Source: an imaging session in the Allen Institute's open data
# A synapse that switches for tens of seconds, among neighbours that follow a film

On one thin branch in the visual cortex of an awake mouse, twelve glutamate inputs sit within 36 µm of each other. Eleven behave much as visual inputs should. They give occasional brief pulses, each at its own moments of a film, and give some of them again when the film is replayed. The twelfth also has a second mode. For up to 52 seconds at a time its signal doubles and breaks into a barrage of pulses, and then it falls quiet, in one case within a second. The input 2.6 µm away barely changes.

The film does not set the timing of these episodes, and the long ones favour periods when the mouse is still. The branch therefore receives fast messages about the scene and a slow one that may concern the animal itself, at synapses almost side by side. This is one branch in one mouse over eleven and a half minutes. It shows that such an arrangement can occur, but not how common it is.

## The system and the experiment

A cortical neuron collects thousands of excitatory synapses. At each, a spike in another cell's axon may release glutamate. If neighbouring synapses are active together, their effects can reinforce each other within the branch. If they are active at different times, the branch mostly pools separate messages. A sensor on the dendrite's membrane shows this input before the cell has combined it. The green sensor used here, iGluSnFR4f, is known to resolve release at individual synapses (Nature Methods 2025, PMC12904790).

The animal was a four-month-old wild-type male, head-fixed on a wheel, with no task. A SLAP2 two-photon microscope sampled four strips of dendrite about 200 times a second, 100 µm deep in primary visual cortex, near the border of layers 1 and 2. The mouse saw 30 s of grey screen, two consecutive showings of a five-minute "zebra noise" film of shifting stripes, and 60 s more of grey. It moved the wheel 30% of the time, typically in bouts of about a second.

Of 23 distinct candidate spots, 18 carried usable glutamate signals. I call these sites or inputs; each is probably one synapse, though some may blend two. They were found by their activity, so quiet synapses are missed. Twelve lie along the main branch, although a second process meets it midway and could carry one or two of them. The branch is thin and beaded, with its sites on or close to the shaft. It could belong to an inhibitory interneuron, but the cell type was not recorded. A red voltage sensor gave no usable dendritic signal, so everything below concerns what arrives at the dendrite and not how the cell answers.

Throughout, "repeatability" is the correlation between a site's signals in the two showings, in 100 ms steps. "Pulse power" is the strength of its fluctuations on a scale of roughly 100 ms, relative to its mean brightness and with photon noise excluded.

## One input alternates between two states

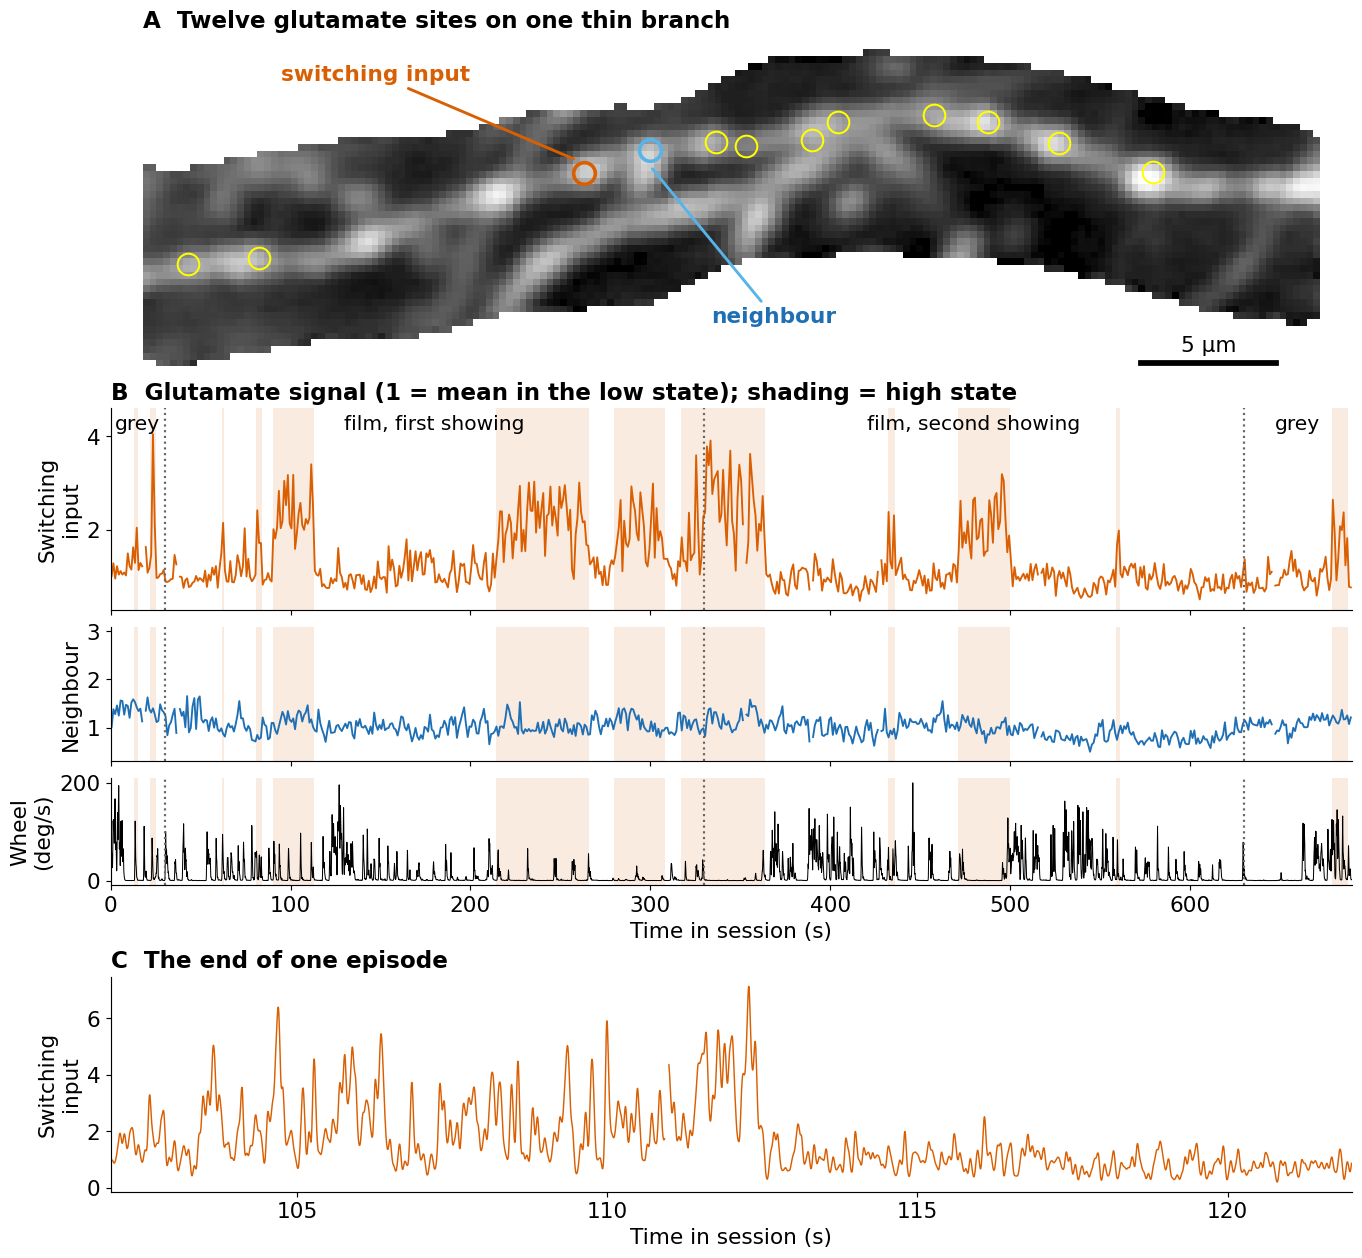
The switching input spent 29% of the session in its high state. Five episodes lasting 23 to 52 s made up most of that time, and seven others lasted 9 s or less. In the high state the site was 2.2 times as bright as in the low state. Its nearest neighbour brightened by 8%, and the other eleven sites on the branch by a median of 6%. No other site divided its time so clearly between two levels.

A small structure drifting into focus could also brighten, but it fits these episodes poorly. Pulse power, which is already scaled to brightness, rose 2.5-fold, so the signal changed in character as well as size. The tissue's average position differed between states by about 0.5 µm over the whole session, but for three and a half minutes the site switched repeatedly with a difference of only about 0.2 µm. The dimmest moments of the high state were also brighter, however. Overlapping release would do that, but so would a local change in the amount of visible sensor, and I cannot fully exclude the latter.

The episodes did not recur with the film. The input was high for 40% of the first showing and 23% of the second, yet high at the same point in both for only 3 s. Stillness predicted it better. Once the mouse had been still for at least 8 s, the input was high 66% of the time, against 20% within 2 s of a movement (p about 0.01, from eleven long pauses).

Only the long episodes favoured stillness. The mouse moved for 16% of their duration, but for about two thirds of the duration of the brief ones, including a 9 s episode during nearly continuous stepping. Nor was stillness sufficient, since the input stayed low through half a minute of rest on the final grey screen. The starts and ends of the long episodes coincided with movement no more often than chance.

The input also had a distant companion. Its slow fluctuations were best matched by a site 73 µm away on another strip (correlation 0.48, against at most 0.31 for any other). That site brightened by only 10% in the high state, but its pulse power more than doubled.

The likeliest mechanism is presynaptic: the axon's parent cell enters spells of rapid firing. That would explain why the change spares the adjacent synapses, whereas a transmitter bathing the whole branch should affect them too. My guess is that the parent cell's long spells go with quiet wakefulness, or a particular posture or direction of gaze. Arousal is known to move different cell types of the visual pathway in opposite directions (Cerebral Cortex Communications 2021, PMC8152899), but nothing here identifies this axon's source.

## Inputs mark particular moments of the film, and often miss them

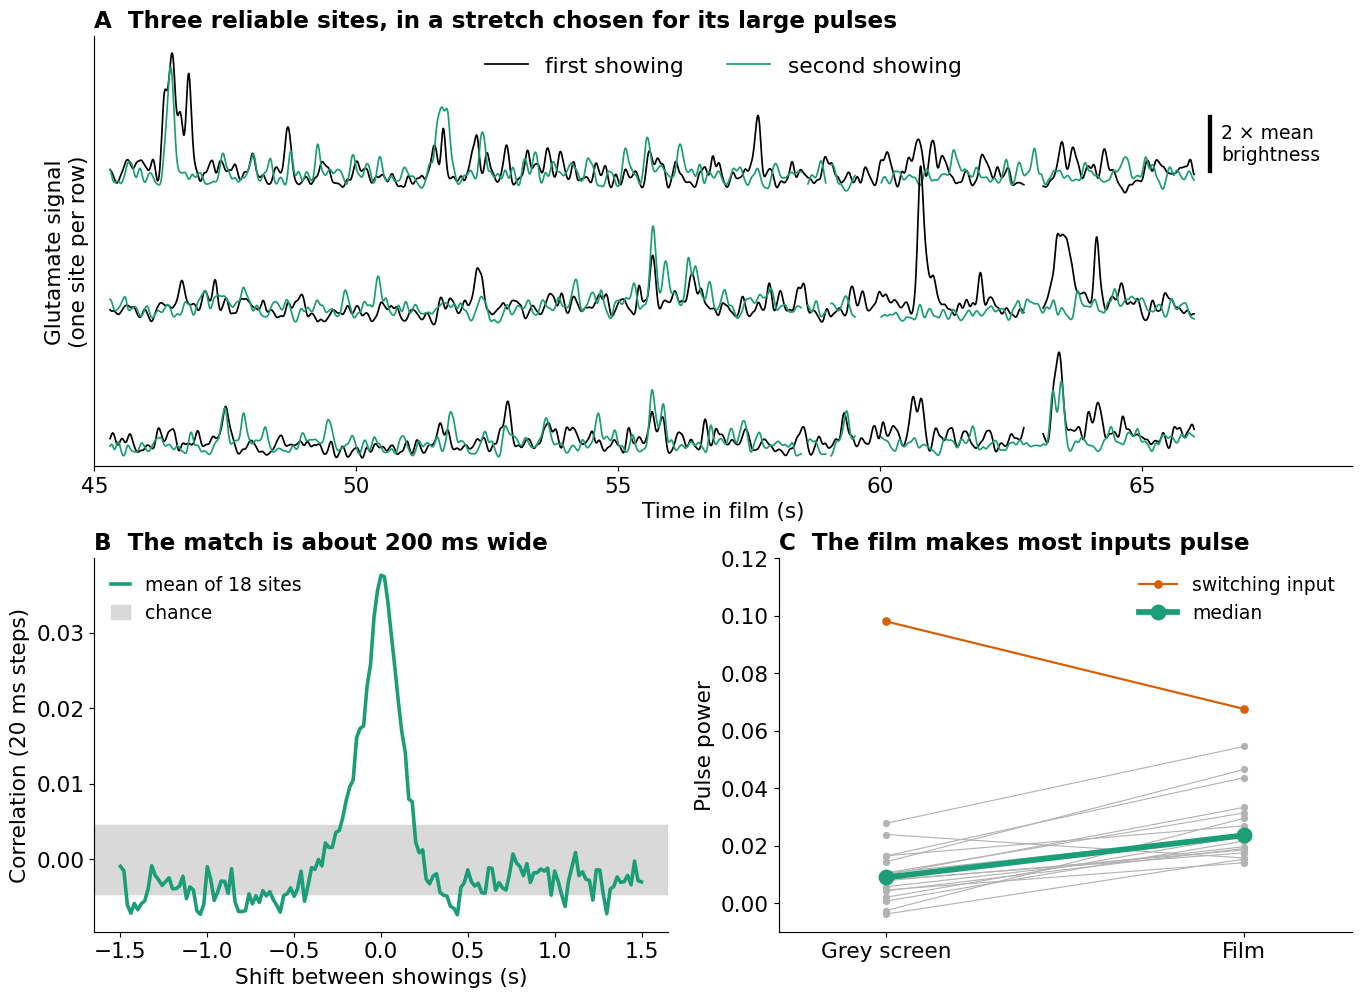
All 18 sites repeated themselves more than chance allows (each p < 0.05); the five spots set aside did not. Repeatability was low, with a median of 0.075 and a range of 0.04 to 0.19, largely because a single synapse yields few photons. With that noise set aside, about a third of a typical site's fast fluctuation recurred with the film. The switching input had one of the smallest shares, about a sixth. Accounting for wheel speed and tissue motion left repeatability nearly unchanged at most sites, and the red light from the same spots barely repeated (0.01).

The recurring part was brief. Agreement between showings peaked within 10 ms of exact alignment and was about 200 ms wide at half height. Among six of the most reliable sites the width ranged from 150 to 290 ms. This width includes any jitter in timing, and is much longer than the sensor's response to a single release. A pulse is probably a short burst of presynaptic spikes, fired while a suitable stripe crosses that cell's receptive field, so its length reflects the film as well as the neuron.

Even a site's favourite moments were uncertain. At its 20 largest peaks in one showing, a site reached the top 5% of its range in the other showing 21% of the time, where chance is 5%. The best site managed 45%. Photon noise both creates peaks and hides real ones, so these values understate the synapses' reliability. Yet the figure also shows unmistakable pulses, several times the mean brightness, that appear in only one showing. Variable presynaptic firing and failures of release probably both contribute, and this recording cannot separate them.

Together the inputs were far more informative than any one of them. The pattern across the 18 sites picked out the correct five-second clip, from 59 in the other showing, 47% of the time, against a chance level of 1.7%. With ten-second clips it was right 76% of the time. A neuron with thousands of such inputs need not depend on any single one being reliable.

## The film more than doubles pulsing, with no clear fatigue

On the grey screen, the typical site had about 40% of the pulse power it had during the film (95% interval 27% to 56%). Sixteen of the 18 sites pulsed more during the film. The difference held for both grey periods and was as large when only still moments were compared, so neither fading of the sensor nor movement explains it. The two exceptions were the switching input and its distant companion, although their grey-screen values rest on a few short episodes.

Average brightness did not rise with the film. The typical site was 20% dimmer in the film's first 30 s than on the opening grey screen, a drop that may include early fading of the sensor. At the other end, the sites were as bright in the grey minute after the film as in its last minute, to within 1%. One reading is that the film mainly gathers release into bursts without adding to the total. Another is that extra blood in the active cortex absorbs enough light to hide a real increase. The last finding below makes the second reading plausible, so only the rise in pulsing is secure.

Recent history did not clearly weaken the inputs. Pulse power in the second showing was a median 83% of that in the first, but sites varied in both directions and the decline was not reliable (p = 0.14). The data allow anything from a slight gain to a loss of a third.

On a shorter timescale, a synapse that had run short of vesicles should respond less just after being active. Here a response to a favoured film moment was instead slightly larger when the site had been active 0.2 to 0.5 s earlier (correlation 0.19). It was about equally related to activity 0.2 to 0.5 s later (0.17). That symmetry suggests a slowly varying drive, with no detectable effect of one pulse on the next. Depression between spikes within a pulse would have gone unseen.

## Neighbours carry different messages

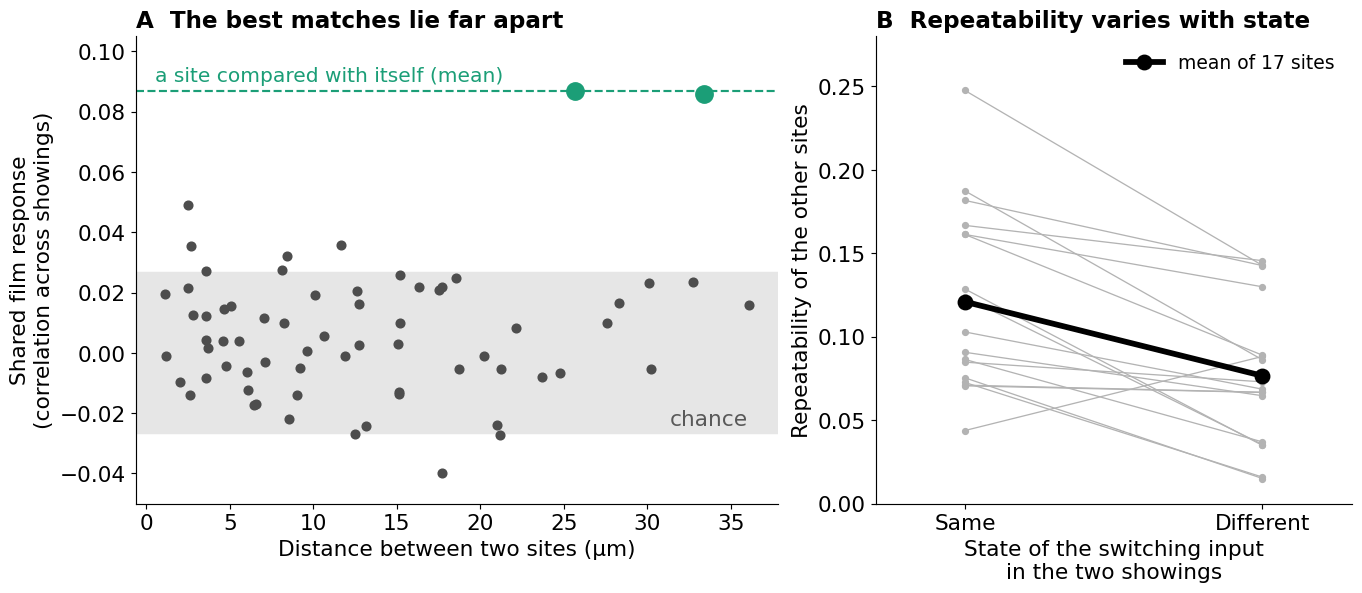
Two sites share a film response if one site's signal in the first showing predicts the other's in the second. On the main branch, a site predicted itself with a mean correlation of 0.087. The 16 pairs less than 5 µm apart reached only 0.010, and the 50 more distant pairs 0.006. Similarity did not fall with distance (p = 0.29). Fluctuations unrelated to the film were also shared about equally by near and far pairs (0.029 and 0.034), as expected of an influence acting on the whole branch or on the light coming from it.

The two best matches were far apart. One site near the end of the imaged stretch shared its film response with partners 26 and 33 µm away, skipping six or more sites in between. Both pairs correlated at about 0.09, which is roughly 60% of the most that their own repeatability would allow. They appeared in both halves of the film and survived allowance for the brightness of the whole field. The partners followed by about 20 ms, too little to distinguish from simultaneous. The best close pair, 2.5 µm apart, matched about half as strongly, which is borderline for chance among 66 pairs.

The matched sites probably receive axons from cells with overlapping receptive fields. The general lack of similarity has two other implications. Glutamate spreading from one synapse does not dominate the signal at the next. And the beaded branch is unlikely to be an axon, whose release sites would all follow the same spikes.

In other work, neighbouring inputs in mouse visual cortex cluster by receptive-field overlap but not by preferred orientation (Iacaruso and colleagues, 2017, as summarised in Nature Communications 2021, PMC8239006). Twelve sites cannot rule out a weak tendency of that kind. They do show that the detected inputs on this stretch of dendrite do not all report the same moments of the film.

## The same film may not always be the same input

The other inputs repeated themselves best when the switching input was in the same state in both showings, which nearly always meant low in both. Their mean repeatability was then 0.12, against 0.08 when its state differed. Sixteen of 17 sites showed the drop (p about 0.02), and it appeared in both halves of the film. Moments when the mouse was still in both showings leaned the same way, but too weakly to rule out a part for movement.

The inputs had not simply gone quiet. During the high state their pulse power was 94% of its usual level, well within chance variation. They pulsed about as much, but less often at the same moments of the film.

The switching input is probably a marker of this change and not its cause. Slow changes at a few other sites predicted repeatability nearly as well, and so did the brain's position along one sideways axis. When that position differed between showings by more than about half a micrometre, repeatability fell from 0.13 to 0.07, although neither the other axis nor the total sideways displacement predicted it. The microscope tracks such shifts, but some loss of optical match may remain. These comparisons were also suggested by the data themselves, and need testing in another session.

My guess is that the mouse settles into postures lasting tens of seconds, with its eyes in different positions. Head-fixed mice are known to couple eye movements to attempted head movements (eLife 2021, PMC8747496). A shift of gaze would put different stripes on each receptive field, changing when inputs pulse without changing how much. A change in arousal could do something similar, and no eye or pupil measurements were available to decide. If either is right, some of what looks like synaptic unreliability arises before the synapse.

## The tissue shifts after movement and during the film

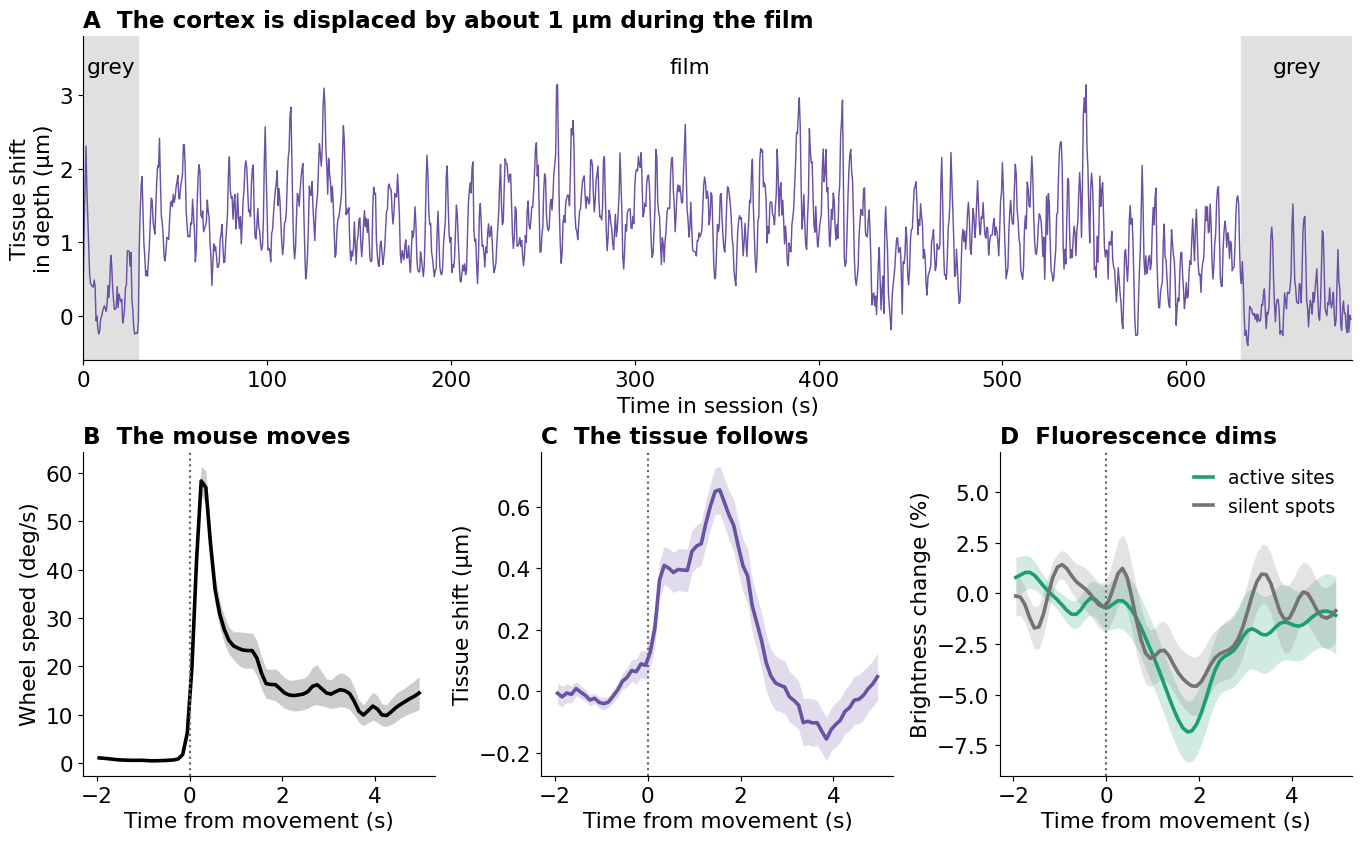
Running is known to strengthen many visual responses in mouse cortex (Current Biology 2013, PMC3661981). This mouse's brief movements produced no clear boost. Across 63 movement onsets, the sites' mean signal changed by less than 1% in the first 0.8 s. Repeatability was 0.12 when the mouse moved in both showings and 0.09 when it was still in both, a difference within chance. Sustained running was too rare to test.

A slower effect was clear. Between 1.2 and 2.2 s after a movement began, the sites dimmed by 6%, with 16 of 18 going down. This looks like a withdrawal of excitation, but four spots on other strips with no detectable glutamate pulses also dimmed, by 4%. Meanwhile the tissue shifted in depth, first by about 0.4 µm with the movement itself and then to a peak of about 0.7 µm at 1.5 s, after the wheel had slowed.

During the film the tissue was displaced in the same direction. With the mouse still, the cortex sat about 0.95 µm away from its grey-screen position. It shifted by 1.1 µm when the film began and returned by 0.8 µm when it ended. There was only one start and one end, each close to a movement, and equally large drops occurred twice in mid-film, so the link to vision is only suggestive.

Blood vessels are the probable cause of the slow changes. Dilating arterioles are known to deform the surrounding brain (Fluids and Barriers of the CNS 2020, PMC7441569). Visual stimulation also dims even an activity-independent green protein in mouse visual cortex, an effect attributed to blood blocking the light, although in that study the start of running brightened it (eLife 2025, PMC12119086). Vessels were not measured here, and after the shortest movements the immediate jolt was the larger shift, so body mechanics contribute too. Whether through blood or a change of focus, much of the apparent suppression after movement is probably optical.

## What this branch receives

This piece of dendrite receives a set of largely independent visual messages, each a pulse timed to within about a fifth of a second that arrives on only some of the occasions it might. Similar messages can land 30 µm apart while adjacent synapses report different things. Among them is one input whose signal doubles for tens of seconds, while its neighbours change by only about 6%.

If that input depolarises the branch during its episodes, it could change how much the neighbouring visual pulses count, making the same scene more or less effective according to what the animal is doing. That is a guess. Testing it would take a working voltage signal from the branch, recorded together with the position and size of the pupil.

